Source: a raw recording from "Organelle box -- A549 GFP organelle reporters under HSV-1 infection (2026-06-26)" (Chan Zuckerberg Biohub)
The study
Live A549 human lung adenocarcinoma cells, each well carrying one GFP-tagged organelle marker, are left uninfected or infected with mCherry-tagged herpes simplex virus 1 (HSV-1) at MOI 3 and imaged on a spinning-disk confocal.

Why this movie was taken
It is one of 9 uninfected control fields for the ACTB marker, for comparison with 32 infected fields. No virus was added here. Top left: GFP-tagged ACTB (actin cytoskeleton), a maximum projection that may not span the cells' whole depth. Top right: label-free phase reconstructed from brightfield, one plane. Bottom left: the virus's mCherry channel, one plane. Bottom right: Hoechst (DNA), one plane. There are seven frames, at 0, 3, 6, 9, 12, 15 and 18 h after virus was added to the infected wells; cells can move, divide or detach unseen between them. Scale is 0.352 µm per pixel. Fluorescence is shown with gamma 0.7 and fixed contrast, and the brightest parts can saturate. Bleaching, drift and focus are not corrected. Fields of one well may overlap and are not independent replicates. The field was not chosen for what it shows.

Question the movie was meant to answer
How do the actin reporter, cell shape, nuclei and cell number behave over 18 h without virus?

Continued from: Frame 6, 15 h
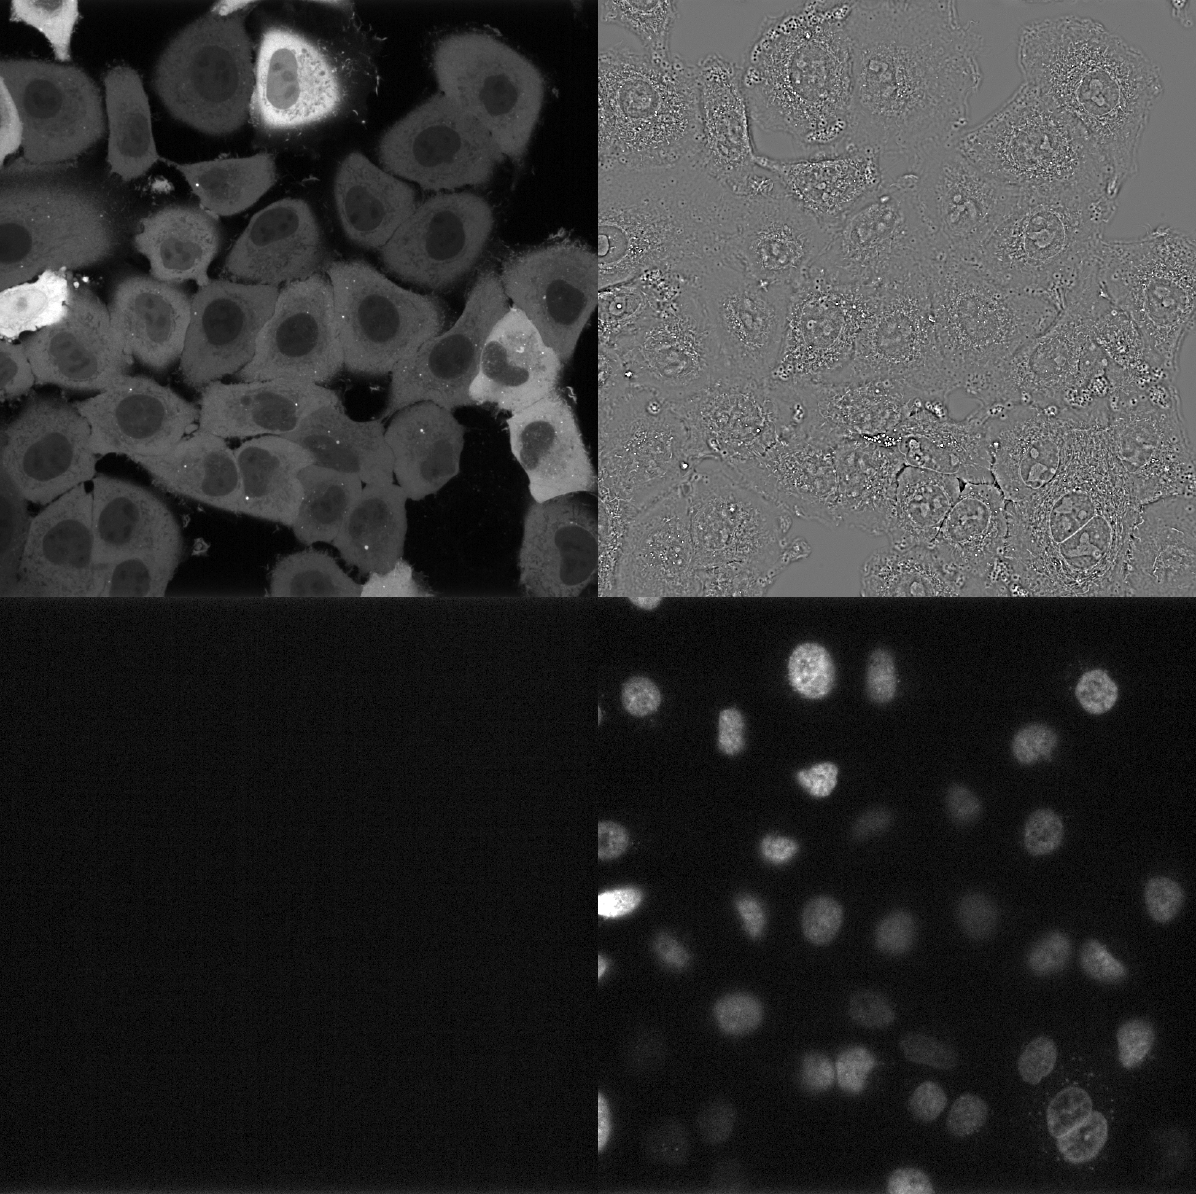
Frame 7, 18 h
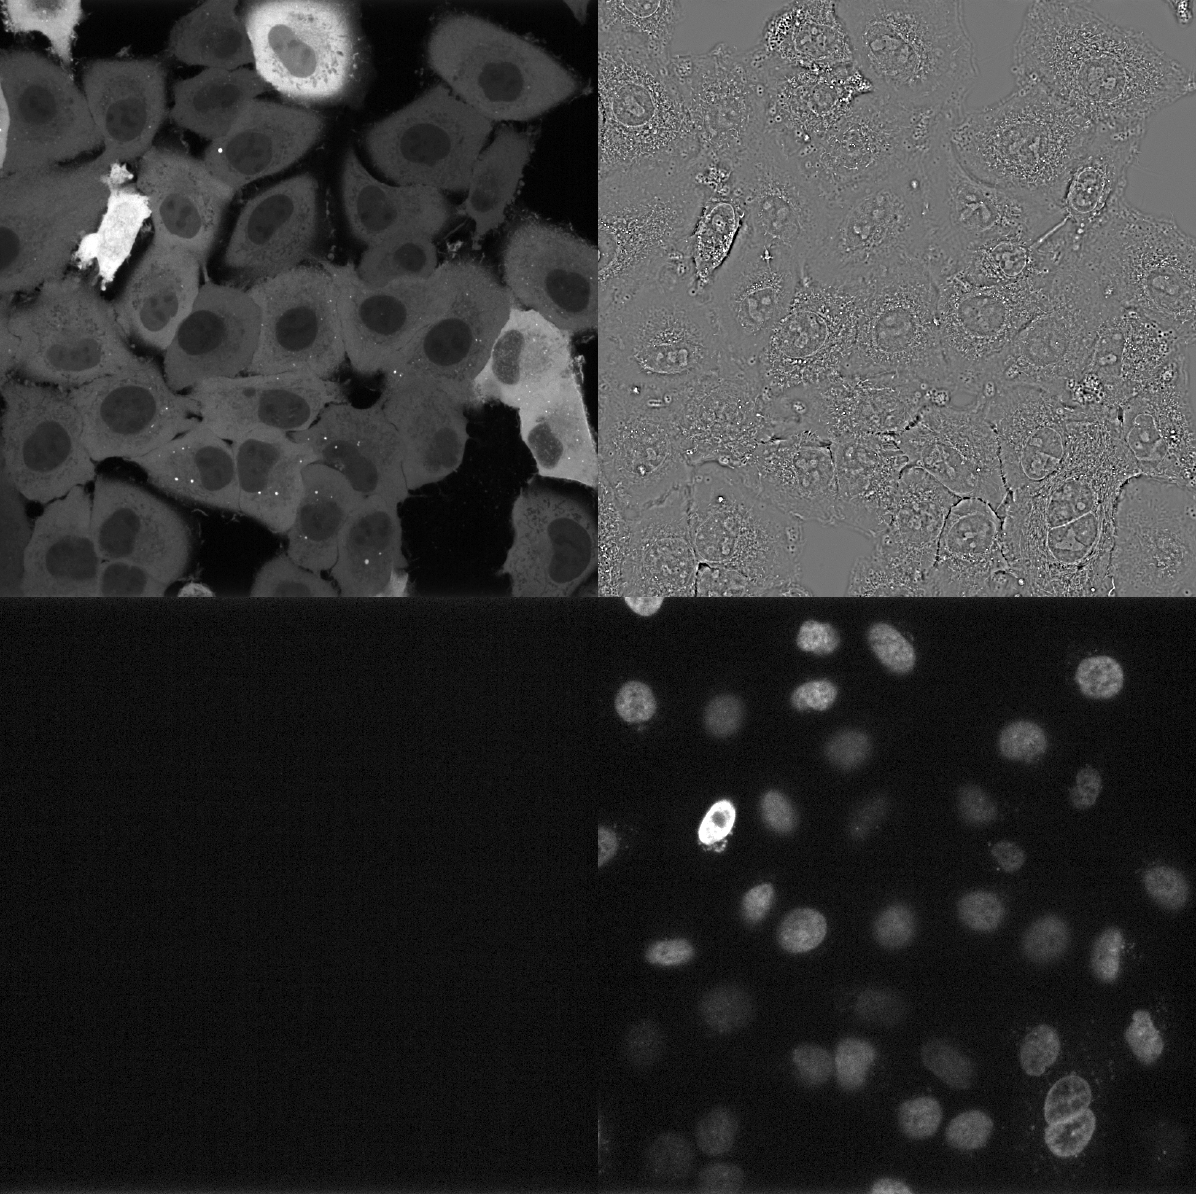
The island keeps dividing and ends the 18 h more crowded and still largely flat. Two more divisions went unseen. The large upper cell with the big, bright nucleus has become two smaller cells. The right-hand cell of the central pair has also divided, leaving small-nucleated daughters well apart; a thin strand in phase joins them, probably the midbody bridge. Actomyosin has presumably finished constricting there, while abscission still waits. The spiky daughter from 15 h has respread.

The strong expresser has moved inward and is now a narrow, raised body with ragged blebs. Its nucleus remains saturated in Hoechst, as at 15 h, but its area, about 130 square micrometres, lies within the range of its neighbours and a nucleolus is still visible, so pyknosis is not shown. ACTB-GFP no longer leaves a dark nucleus there, either because the nuclear barrier is failing or because thick cytoplasm overlies it in the projection. Stress or early death, possibly unrelated to virus, is plausible but unproven.

ACTB remains mostly diffuse, although bright puncta look more numerous in the lower cells; movement during the projection could inflate the count. The reporter-dark gap at lower right is partly occupied by a probably binucleate, non-expressing cell, so ACTB alone overstates open substrate. Uninfected cultures thus show rounding, blebs and puncta too.

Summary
A549 cells use one actin pool to spread, round up, divide and respread. At 0 h they form loose islands with ruffled lamellae, and ACTB-GFP is mostly diffuse, probably largely soluble. At 3 h one cell is furrowing, with fibres that probably hold it to its former footprint; in other cells such fibres guide respreading (PMC7614879). By 6 h its daughters are flat again, so rounding reverses within about 3 h. Divisions continue through 9 h and are most frequent between 9 and 15 h, when many must be inferred because cells were replaced by smaller pairs. At 12 h three cells show successive stages: chromatin clumped with actin still excluded from the nucleus, condensed chromatin in a flat cell that has lost this exclusion, and rounded metaphase. Meanwhile the compact pair spreads behind a leading ruffle (9 h), then settles into broad lamellae (15–18 h). By 18 h daughters and spreading cells have filled much of the open substrate: reporter-bearing area rises from about 42% to 79% of the field.

One strong expresser is a narrow, ragged, blebbing body by 18 h, with a Hoechst-saturated nucleus of ordinary size that keeps a nucleolus. Stress or early death is possible but not shown. A very bright, ragged margin at the left edge at 9 h may be the same cell.

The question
Partly answered. Cell number clearly rises: I count roughly 27 nuclei at 0 h and 41 at 18 h. About 15 inferred divisions fit this, though migration across the borders and focus make both counts approximate. Cells stay flat except around mitosis (3 and 12 h), in the compact pair at 0 h and in the one narrow, raised cell at 18 h. Nuclei stay mostly smooth and oval, some indented, with Hoechst changes confounded by focus. The mCherry channel stays flat, whereas in an infected field it clearly brightens from 6 h, so it is consistent with no virus. ACTB stays diffuse, with puncta throughout; its slight dimming, about 12% in typical cells here and 5% in another field of this well, could be bleaching or thinning of spread cells. Filament architecture is not resolved, and one field with 3 h gaps cannot give rates of mitosis or death.

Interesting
1. A nearly reporter-negative cell keeps two tightly apposed nuclei from 0 to 18 h without dividing. It may be arrested after failed cytokinesis, or simply cycling slowly. I am confident of the paired nuclei, less so of arrest. Membrane labelling would confirm a single cell; EdU, p21 staining and longer imaging would test arrest.

2. Single large ACTB-GFP bodies pass to one daughter, while diffuse reporter is shared (12–15 h). They may be aggregates or actin-bearing vesicles; aggresomes in other mammalian cells are likewise inherited by one daughter (PMC1750924). Inheritance is moderately clear; identity is unknown. Frequent z-stacks, phalloidin, LAMP1 and p62 staining, and FRAP would help.

3. The bleb-bearing cell is a very strong expresser. Another at the top keeps an elongated, slightly waisted nucleus and a cytoplasm mottled with small reporter-free gaps at 15–18 h, but phase does not show these as vacuoles and they may simply be organelles. A third bright cell divided by 12 h; one daughter has an indented nucleus at 15 h, yet both survive. High ACTB-GFP could be harmful, but contraction also concentrates reporter, so this link is weak. Sorting cells by expression and tracking division and caspase activity, with a GFP-only control, would test it.

